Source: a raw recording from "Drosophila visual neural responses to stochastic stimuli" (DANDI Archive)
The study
The authors image motion-detection neurons in the optic lobe of living Drosophila by two-photon microscopy during visual stimulation. They alter ion channel expression in single cell types to ask how input timing affects the speed tuning of motion detection. T4 (light edges) and T5 (dark edges) are direction-selective; Tm3 is one of the excitatory inputs to T4.

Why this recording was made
It is one of many across genotypes, not selected for its content and possibly uneventful. This female overexpresses the potassium channel slowpoke in Tm3; GCaMP6f in T4 and T5 brightens as calcium rises. Left: fluorescence, fixed contrast. Right: dF/F against each pixel's 25th percentile in this clip, from -43.1% (black) to +271.1% (white), dim pixels damped. The clip covers 0 to 59.69 s, the start of a longer recording: 195 frames, about 0.31 s apart, each averaging 4 raw frames, which blurs faster changes. Times assume 13 Hz (the series header says 3 Hz, taken as an error). Smoothed by 1 px and enlarged 2x; scale and orientation unknown. The stimulus shown is not stored. Horizontal stripes or uniform flicker are probably stray stimulus light; black margins or jumps can come from earlier motion correction.

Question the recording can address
Does calcium signal in T4 and T5 neurons change during this minute, and if so where and when?

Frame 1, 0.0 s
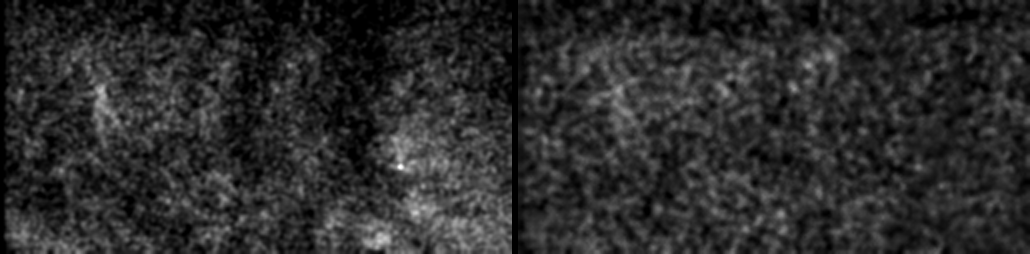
T4 and T5 neurons compute the direction of visual motion in the fly's optic lobe. From other work, T4 dendrites in the medulla combine inputs that differ in timing and position along the direction of motion, T5 dendrites do the same for dark edges in the lobula, and both send axons to four lobula plate layers, each tuned to one direction [PMC6338461]. When the preferred motion depolarizes a cell, calcium enters and GCaMP6f brightens. Tm3 helps supply T4's excitatory drive. Slowpoke is a calcium-activated potassium channel that helps repolarize neurons [PMC3628981], so extra copies probably hasten Tm3's repolarization and alter when its input reaches T4, perhaps shifting the preferred speed. T5 takes its main excitation from other Tm cells and offers a comparison within the same fly.

At the start, most of the neurons appear near their resting calcium level. Resting fluorescence is faint and patchy: it is strongest in one broad zone with a few compact bright spots. A short, narrow streak elsewhere, perhaps a neurite or terminal cluster, stands well above the surrounding grain in dF/F, so its calcium is probably raised. The slight elevation along the neighbouring band is too weak to judge from one noisy frame. Which neuropil this is remains uncertain.

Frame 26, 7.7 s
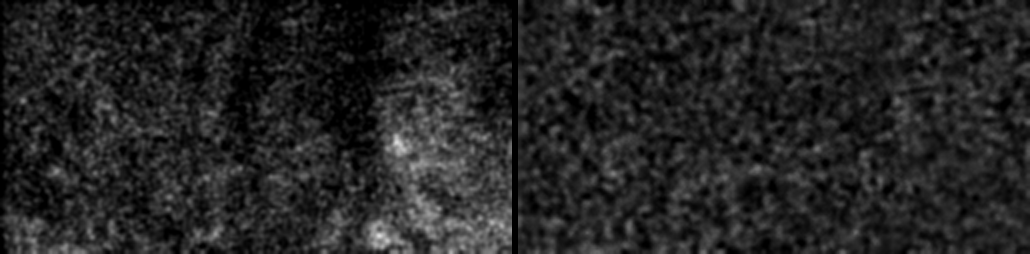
The T4/T5 processes that began elevated fall to low calcium and stay there. The narrow streak brightens further at 0.3 s, loses most of its signal by 0.9 s and is in the noise by about 1.5 s, a decline plausible for GCaMP6f once calcium entry stops and the ion is pumped out and buffered. A small site near the edge beside the broad zone's compact bright spot is weakly raised around 0.9 to 1.5 s, then also settles.

A fainter, wider haze sinks more slowly, until about 3.4 s, and does so over the whole field. It is therefore better read as stray stimulus light dimming than as calcium, and the early local signals may be the end of a response to that change or to something before the clip.

The broad bright zone keeps its fluorescence, which argues against marked bleaching; its brightness probably reflects dense labelled processes or higher resting fluorescence. From 3.7 to 7.7 s no response stands out and the background light is low and steady, so probably nothing effective moved in view of these cells.

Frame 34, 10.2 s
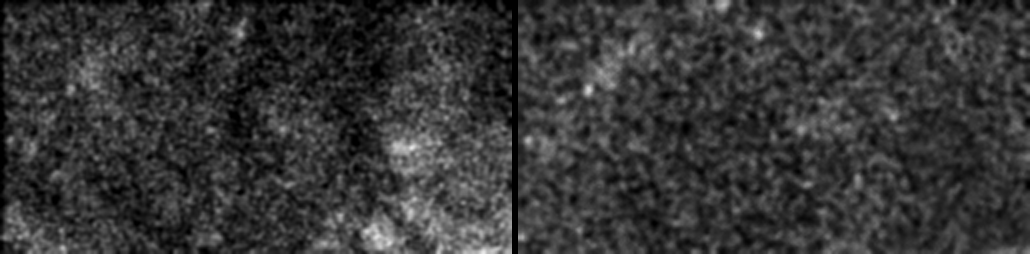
T4/T5 processes now leave their quiet state, with calcium rising in separate small patches. The change coincides with a field-wide rise in background from about 8 s, of similar size in dark gaps and bright tissue, which is probably stray light from a stimulus growing brighter. At 8.0 to 8.3 s a narrow process and a small site at the edge beside the compact resting spot brighten briefly. Around the process a diffuse patch then builds unevenly into an oblique band with hot spots by 9.8 to 10.2 s. A second focus, between this patch and the bright zone, emerges at 8.6 s, peaks near 9.5 s and then weakens. A third, near the same edge as the first small site, is clear at 9.2 to 9.8 s and largely gone by 10.2 s, as small spots appear along the opposite edge.

This staggering fits local changes on the display reaching different retinotopic groups in turn, or cells with different preferences answering the same event. The bright zone's low dF/F says little about the light, because the same added light is a small fraction of its high resting signal.

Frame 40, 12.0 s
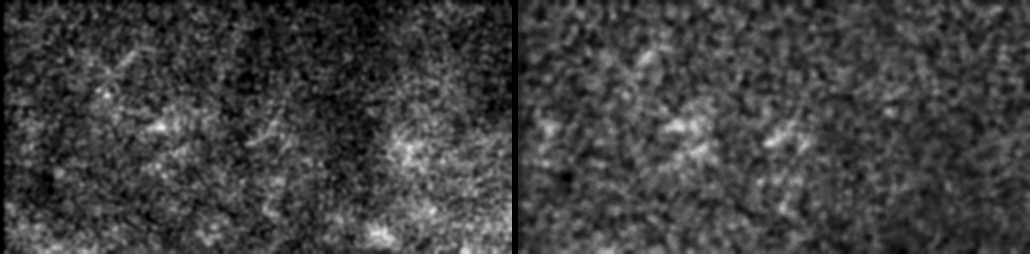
T4/T5 activity changes character: scattered patches give way to a group of active processes that begins to move across the field. The oblique band shrinks to an arc at 10.5 s and is almost gone by 11.1 s, a decline plausible for GCaMP6f once calcium entry stops. At 11.1 s a compact site close to the edge beside the compact resting spot brightens within one frame; it spreads and weakens at 11.4 s and is nearly gone by 11.7 s. By then a weaker cluster is active farther in, and by 12.0 s two clusters of short, parallel oblique streaks are elevated in mid-field, probably neighbouring neurites or terminals. A thin, curved process near the old band brightens at the same time.

The stepwise shift from the edge to mid-field in about a second suits an edge or pattern crossing successive retinotopic columns, each group's calcium falling once its drive has passed. The background light climbs throughout, so the stimulus is probably brightening. Its true direction in visual space cannot be read here, and the curved process lies off the path of the advance.

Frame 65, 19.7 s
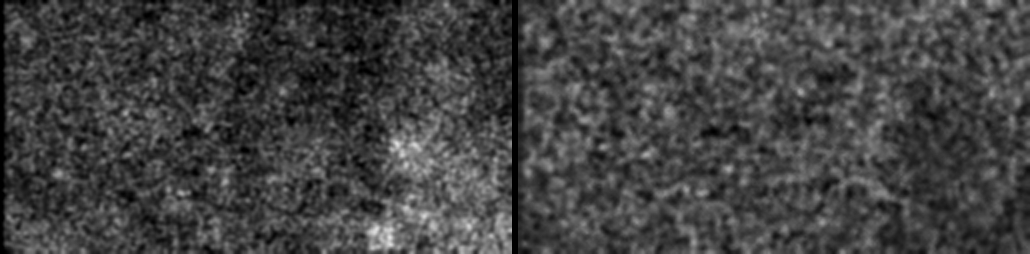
T4/T5 activity completes its sweep across the field, and the cells then return to rest. The mid-field activity advances at 12.3 and 12.6 s and reaches the opposite edge at 12.9 to 13.2 s as a compact site that exceeds the top of the dF/F scale. From its start near one edge the wave has crossed about four-fifths of the field in 2 s, along a strip well away from the bright zone. This is what retinotopic columns of one directional subtype should do as an edge passes. The background light rises until about 13 s, so a light edge, and hence T4, is the likelier source, though this is a guess.

A branched process off this path is strongest at 13.5 s and fades by 14.2 s. Part of the bright zone rises weakly, by about 15%, from 12.3 to 14.5 s, so the zone is not wholly unresponsive.

From about 15 to 19.7 s no convincing response appears although the background stays high. The raised, grainy dF/F is added light rather than calcium, and a steadily lit display without movement would leave these cells unexcited.

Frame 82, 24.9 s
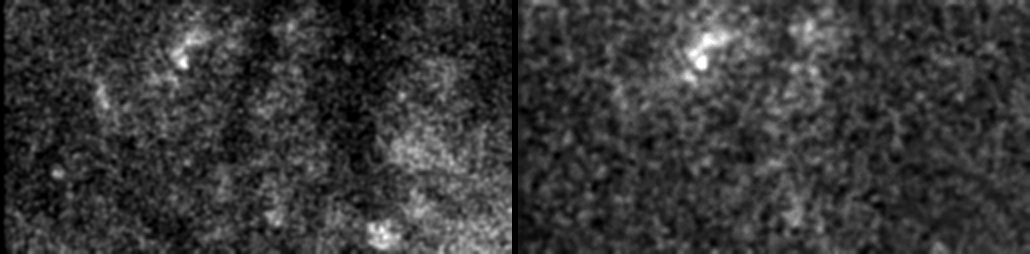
T4/T5 neurons enter a second active period after about 7 s of rest, now as the background light begins to fall. A short oblique process near the edge where the first sweep ended brightens at 21.2 to 21.5 s and stays elevated, changing shape, until about 24.3 s. That outlasts most earlier responses, so calcium entry was probably sustained or adjacent processes were driven in turn. The compact resting spot beside the bright zone also gains about a third at 21.8 to 22.2 s and then drops back.

From 23.4 s a second sweep runs across the field in the same direction as the first. Sites near the edge beside that resting spot brighten at 23.4 to 23.7 s, mid-field clusters in two parallel strips follow at 24.0 to 24.3 s, and by 24.9 s an oblique cluster with hot spots farther along is the strongest response.

An edge moving the same way as before, but darkening the display, would explain the shared direction with opposite light change. In that case T5 cells probably carry this sweep, though the two cell types are not separated here.

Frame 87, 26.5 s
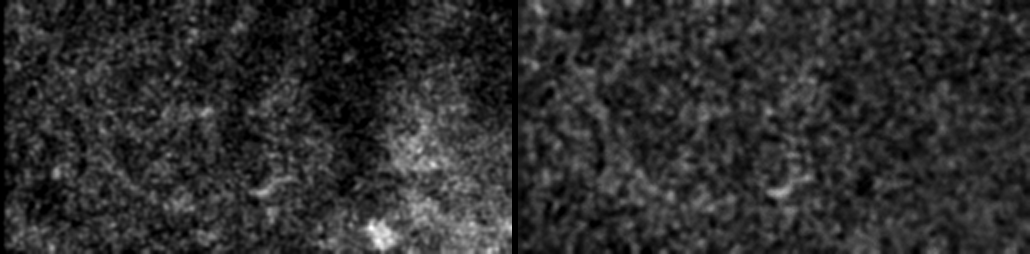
T4/T5 activity finishes its second sweep and passes to a band of processes nearer the bright zone, then subsides. The oblique cluster moves on toward the edge and loses most of its signal by 25.2 to 25.5 s. It lay in the same strip of tissue as the first sweep, so the same directional layer was probably driven twice, once with rising and once with falling light. From other work, T4 and T5 cells tuned to the same direction share a lobula plate layer [PMC6338461], which would explain the shared strip.

A chain of patches in the strip nearer the bright zone is strongest at 25.2 to 25.5 s and fades unevenly from 25.8 s. A long, thin process, probably a neurite, becomes visible on the far side of the field at 25.5 s, extends at 25.8 to 26.2 s and is nearly lost by 26.5 s. Calcium may have filled it, though a slight depth change could also have revealed it.

By 26.5 s only a short curved process at the band's end remains clearly elevated. The background light is still falling, so the driving stimulus may be near its end.

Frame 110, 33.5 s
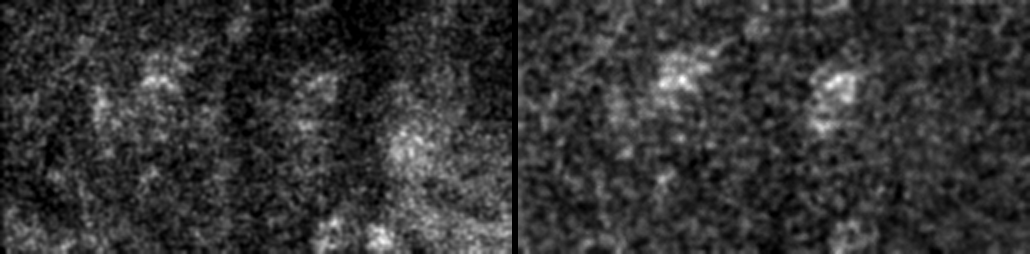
T4/T5 neurons complete their second active period, rest for several seconds, then enter a third as light returns. The short curved process has lost its signal by about 27 s, and calcium in the fine processes stays near rest until 32 s while the background is at its dark level. The exception is the compact resting spot beside the bright zone, which rises by about a quarter from 29 to 32 s and falls back by 32.6 s. It might belong to a cell slowly excited by darkness, although a small depth change could look the same.

The background begins to climb at 32 s. A thin, curved process near the edge beside that spot brightens weakly at 32.3 s, and from 32.6 s two well-separated clusters build, reaching strong elevation at 32.9 to 33.5 s. The one nearer the bright zone lies at the same place as the second focus of the first rise in light, at 8.6 to 9.8 s.

Cells there therefore respond about a second after the light starts rising in both cases. This supports a recurring brightening stimulus that drives distant retinotopic groups together.

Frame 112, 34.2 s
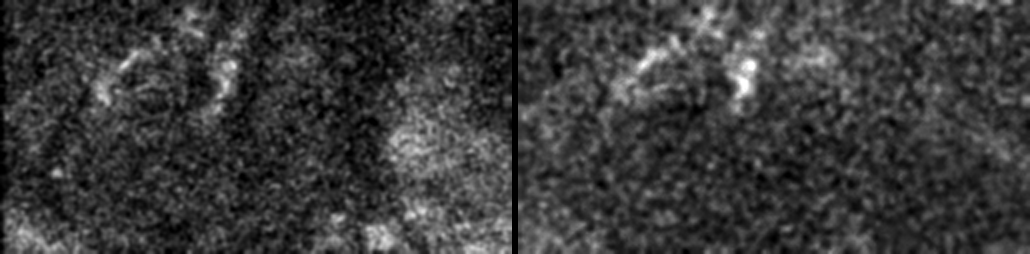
T4/T5 activity in the third period moves rapidly among groups of processes, reaching one edge of the field and starting inward from it. Both clusters that were high at 33.5 s lose most of their signal by 33.8 s, as a patch, a short oblique process and a beaded chain brighten near the edge where the first two sweeps ended. By 34.2 s these have weakened in turn. Calcium is then highest in a thin oblique process and in a compact, curved one slightly deeper, probably neurites or terminals. Part of the bright zone is also raised, by about 14%.

This handover fits a changing stimulus driving different retinotopic groups while the background light climbs. The move toward the edge involves the clusters already active since light began to rise; the inward step that follows may belong to a different group of cells. Losing most of a cluster's signal within one 0.31 s step is fast even for GCaMP6f, so a slight depth change cannot be excluded, but the labelled resting structures keep their places.

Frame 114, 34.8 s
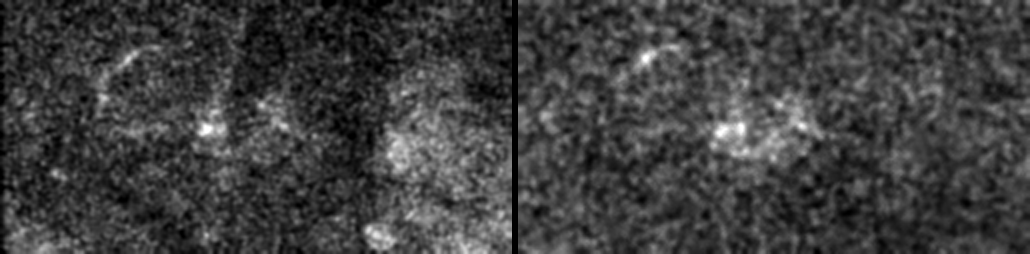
T4/T5 activity now advances in an orderly way within one place instead of jumping across the field. The compact, curved process keeps its high calcium at 34.5 s while tissue just deeper along the same line joins it, forming one elongated active strip. By 34.8 s the strip's outer part has faded, its deep end is brightest, and a neighbouring branched cluster toward the bright zone has risen.

Such stepwise recruitment would suit an edge or pattern crossing adjacent retinotopic columns, with each group's calcium falling after its drive has passed. Spread along single neurites is an alternative, since individual cells are not resolved.

The thin oblique process nearer the edge behaves differently: it sharpens into an arc at 34.5 s and is still elevated, though weaker, at 34.8 s. Because this arc and the compact resting spots hold position, sideways drift cannot explain the inward shift, but a depth change through tilted processes still could.

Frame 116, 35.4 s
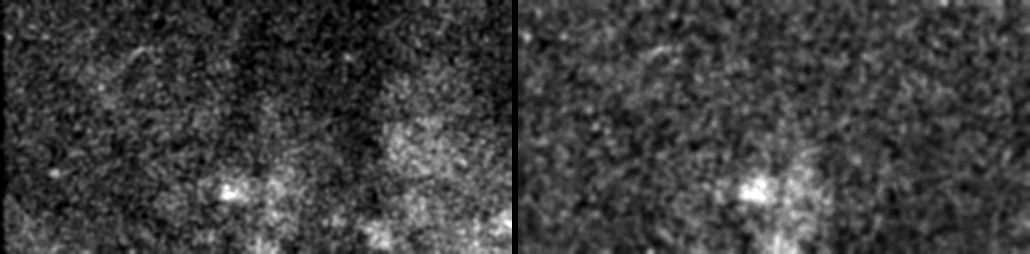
T4/T5 activity continues its orderly advance away from the edge near the arc and reaches the opposite side of the field. At 35.1 s the earlier compact site has faded while one farther along rises to the top of the dF/F scale, and an oblique band forms where the branched cluster was. By 35.4 s the band's signal lies farther on, beside the compact site and at the field's edge; the compact site is weaker but still high.

This third sweep has crossed most of the field in under 2 s, about as fast as the first two but in the opposite direction. It also runs along a neighbouring strip, nearer the bright zone, part of which was nearly silent in those sweeps. A reversed stimulus recruiting the oppositely tuned subtype in an adjacent lobula plate layer would produce both differences, although the layer is not marked. The background light has been climbing through most of this advance, so T4 is the likelier source.

The arc behaves independently, peaking at 35.1 s and nearly fading by 35.4 s. A depth change through tilted processes would not readily explain two strips swept in opposite directions.

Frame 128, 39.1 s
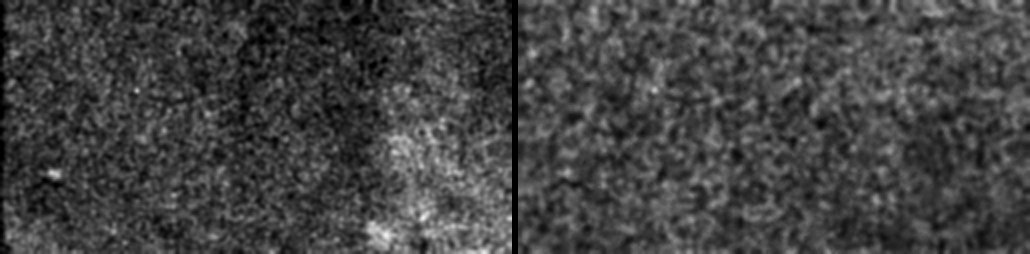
T4/T5 neurons finish their third active period and return to low calcium. The strongly elevated compact site and the band beside it lose most of their signal by 35.7 s, leaving a patch at the field's edge that is nearly gone by 36.3 s. This remnant lies where the sweep was heading, as expected if a stimulus passed out of the imaged columns, although ordinary decay from a late-activated site would look similar. The fall takes one to two frames, quick but possible for GCaMP6f after calcium entry stops.

The background light pauses in its climb near 36 s and then rises to a plateau by about 37.8 s. During this last rise a weak patch at the opposite edge and a faint short process appear at 36.9 to 37.5 s, but neither develops into a sustained response.

From about 38 s the cells are near rest under steady light, as they were after the first sweep. The evenly raised dF/F is added light, which suggests again that steady illumination alone does not keep these cells active.

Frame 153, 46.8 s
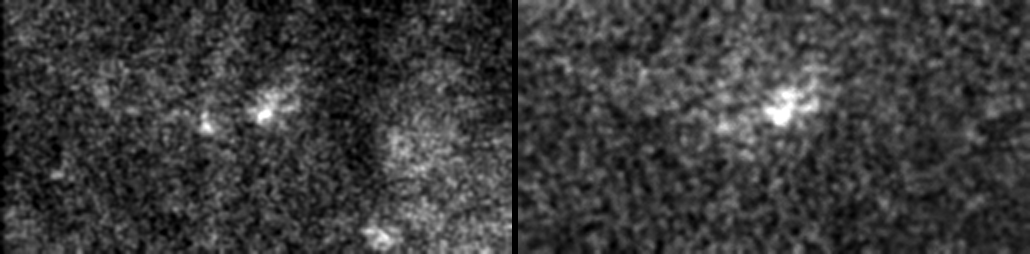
T4/T5 neurons rest for several more seconds under steady light and then enter a fourth active period as the light begins to fall. Calcium stays near baseline from 39.1 through 44.9 s. The background starts dropping near 45.2 s, and at 45.5 s a thin, straight oblique process lights up on the side far from the bright zone, probably a neurite filling with calcium along its length.

At 45.8 s a compact site close to the edge where the third sweep began jumps from rest to beyond the top of the dF/F scale, and it stays very strong at 46.2 s. By 46.5 s two parallel groups are active a little farther in, and by 46.8 s a branched mid-field cluster and a weaker compact site beside it have taken over while the edge site is at rest.

Activity is thus sweeping inward along the strip nearer the bright zone, in the same direction as the third sweep but with falling light. A dark edge moving the same way as the previous light edge would explain this, with T5 the likelier source. The thin process may belong to other cells.

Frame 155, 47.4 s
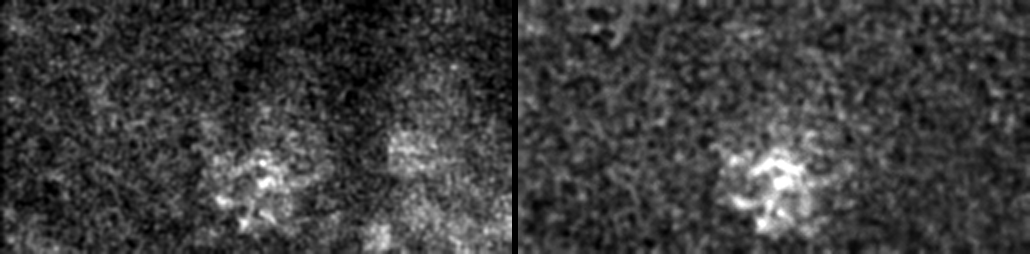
T4/T5 activity in the fourth period keeps advancing across adjoining processes and recruits a larger group with each step. By 47.1 s the branched cluster has dimmed and become diffuse, while a compact two-lobed site beside it reaches the top of the dF/F scale and a short curved process and faint parallel strands join in. By 47.4 s that site has faded, and calcium is high in a branching network displaced farther in the same direction. Its interlaced branches suggest overlapping dendrites or terminals of several neighbouring cells, though their type remains unresolved.

The pace matches that of the third sweep, and the active tissue overlaps the same strip. This suits an edge reaching successive retinotopic columns of one directional subtype. Two neighbouring strips advance abreast, so cells of adjacent layers, or two branches of the same columns, may be driven together.

The background light is lower than before the period began, which favours a darkening stimulus. The compact resting spots persist within the noise, so there is no clear sign of a depth change large enough to create this handover.

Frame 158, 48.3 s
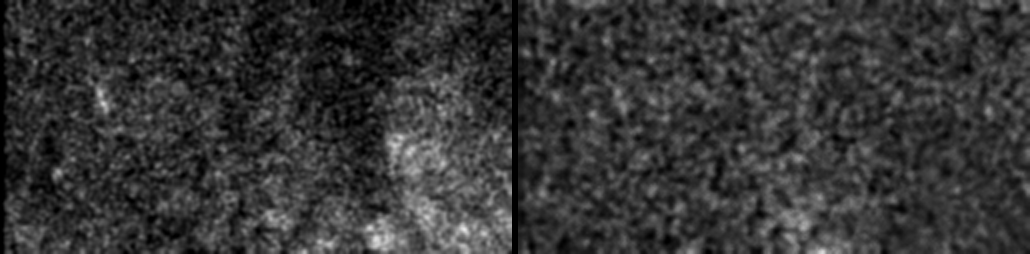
T4/T5 activity in the fourth period concentrates at one intense site, reaches the edge of the field and mostly dies away. By 47.7 s the network's arch-shaped upper branches have lost most of their signal, while calcium in a compact site farther toward that edge exceeds the top of the dF/F scale, perhaps where several strongly driven terminals or dendrites overlap. By 48.0 s this site is much weaker and a patch at the edge itself has risen; by 48.3 s only faint elevation remains there.

From 45.8 to 48.0 s the wave has crossed most of the field, as expected if an edge were crossing successive retinotopic columns and leaving the imaged ones, though ordinary decay would explain the final fading. The first two sweeps shared one direction and one main strip; the third and fourth share the opposite direction and a neighbouring strip. Within each pair the first came with rising light and the second with falling light. T4 and T5 cells with the same preferred direction, sharing a layer, would give this pattern, but the stimulus itself is not recorded.

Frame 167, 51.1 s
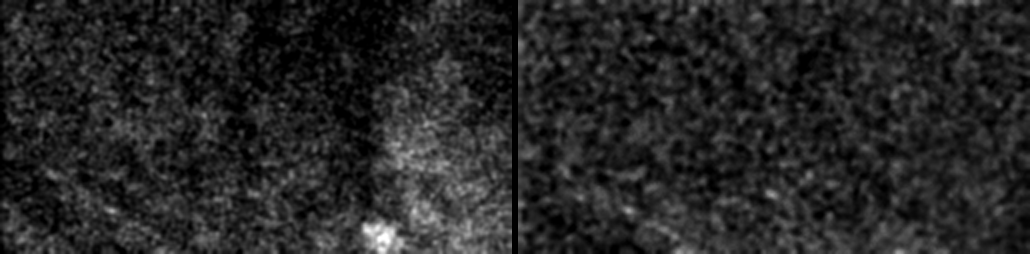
T4/T5 calcium rises again weakly after the sweep, first at its mid-field end and then in fine processes on the side far from the bright zone. The faint remnant gains small spots at 48.6 s and becomes a loose, branched patch at 49.2 to 49.5 s. Most of it is gone by 49.8 s, leaving a short compact site that flickers through 50.5 s. Thin, roughly parallel oblique strands, probably neurites, are visible from about 49.5 s as two lines; they stay modest through 50.8 s, and part of one remains weakly elevated at 51.1 s.

A long process of similar orientation on the same side appeared at 25.5 to 26.2 s, also late in a fall of the background light. Neighbouring processes may therefore receive a weaker drive near the end of dimming, perhaps because they look at a part of the visual field that darkens last. The strands do not visibly travel, so they show no direction of motion.

The compact spot beside the bright zone rises at 50 to 51 s as the light nears its lowest level.

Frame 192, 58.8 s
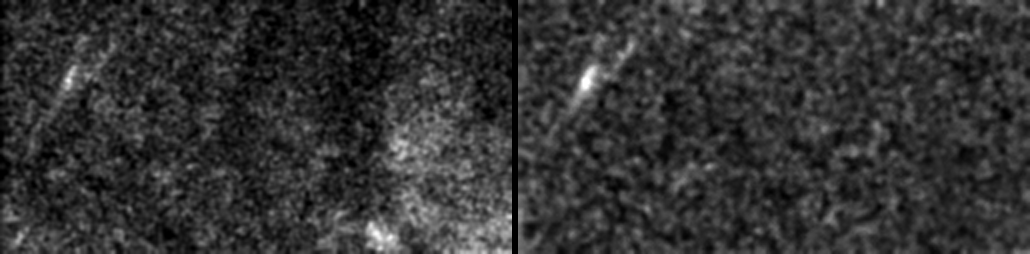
T4/T5 neurons rest for about five seconds in the dark and then enter a fifth active period as light returns. The oblique strands have faded by about 52 s, and calcium in the fine processes stays near baseline through 56.3 s. The compact spot beside the bright zone does the opposite: it climbs to about 1.6 times its usual brightness by 52 s, holds through 56 s, and falls by 58 s as the light rises. It may belong to a cell held excited by darkness. A depth change is possible, because the dark interval early in the clip brought no such rise.

From 56.6 s a focus between mid-field and the bright zone brightens, peaking near 57.5 s at the place that answered the first and third rises in light. A faint process on the far side appears at 57.8 s, and by 58.8 s it is a long, forked neurite with a strongly elevated swelling near its fork. Calcium probably fills a branching dendrite or axon, although two crossing neurites could look the same. The return of an early focus about 48 s after its first appearance makes a repeating stimulus cycle likely.

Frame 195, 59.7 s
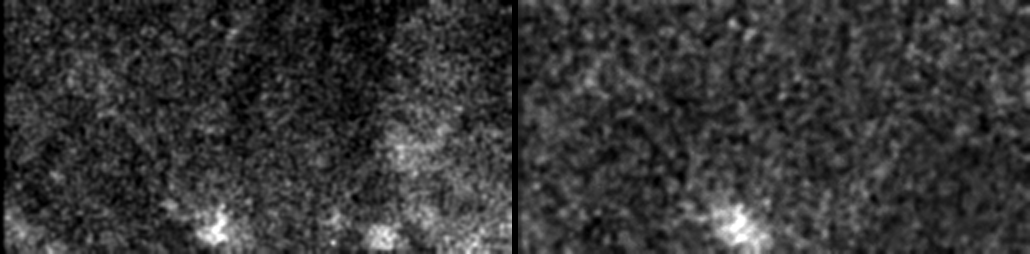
T4/T5 activity in the fifth period passes from the forked neurite to a separate group of processes, which is still strongly elevated when the clip ends. The neurite's thin arms largely fade by 59.1 s, while its swelling shrinks to a small spot at 59.4 s and is nearly gone by 59.7 s. Thin branches may clear calcium faster because they have more membrane per volume, or simply drop into the noise sooner.

Near the field's edge, between the neurite and the bright zone, a patch absent at 59.1 s rises at 59.4 s and has an intense core by 59.7 s, perhaps overlapping terminals or dendrites of several driven cells. It lies where the first sweep began at 11.1 s, so the first stimulus is probably repeating after about 48 s, although the clip ends before any movement can be seen.

Across this minute, then, calcium changes in five active periods, each tied to a rise or fall of the background light. The first four include sweeps across the field, two in each direction. Without the stimulus record, preferred directions and slowpoke's effect cannot be judged.

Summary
T4 and T5 neurons detect the direction of moving light and dark edges by combining inputs that differ in timing and position. From other work, preferred motion depolarizes them and lets calcium in, which GCaMP6f reports. Extra slowpoke probably changes Tm3's timing, and so T4's input.

After an early, weak signal faded by about 1.5 s, calcium rose in five active periods: about 8 to 14 s, 21 to 26.5 s, 32 to 36 s, 45.5 to 51 s, and from 56.6 s to the end of the clip. Each began as the background light started to rise (first, third, fifth) or fall (second, fourth). That light adds nearly equally to dark gaps and bright tissue, so it is probably stray stimulus light. Within the first four periods, activity swept across most of the field in about 2 s: in one direction at 11 to 13 s and 23.5 to 25 s, and in the opposite one at 34 to 35.5 s and 46 to 48 s. Between periods the cells rested, under both steady light and darkness.

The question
Yes: calcium signal changes, and the movie answers when and where clearly, but which cells only partly. The first two sweeps share one main strip; the third and fourth run along a neighbouring strip nearer the bright zone. The bright zone itself responds only weakly, by about 7 to 16%. The evenly raised dF/F at 15 to 20 s and 38 to 44 s is light, not calcium. Sweeps with rising light are probably carried mainly by T4 and those with falling light by T5, but this is an inference. The layer is not marked, and scale and orientation are unknown. In four other flies of the study, including two genetic controls, activity also came in bursts near these times, so its occurrence is not an effect of slowpoke. One clip per fly without the stimulus record cannot show direction or speed tuning, or slowpoke's effect on them.

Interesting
1. Sweeps in opposite directions used neighbouring strips, while sweeps with opposite light changes but the same direction shared one. Each strip may be a lobula plate layer where T4 and T5 terminals of one preferred direction lie together. A replicate fly of the same genotype showed the same pairing. Confidence is high for the sweeps, moderate for the layers. Stimulus-aligned repeats with a layer marker would test this.

2. Sites active at 8 to 11 s became active again about 48 s later, suggesting a repeating cycle of four stimuli. Confidence is moderate, because only the start of the second cycle is in the clip. The rest of the recording would show whether each sweep returns.

3. The compact spot beside the bright zone brightened during dimming or darkness, most strongly at 51 to 57 s. It may belong to a cell excited by darkness, or have moved into focus, since the dark interval at 4 to 7.5 s brought no rise. Confidence is high for the change, low for its cause. Volumetric imaging over several dark intervals would separate these.

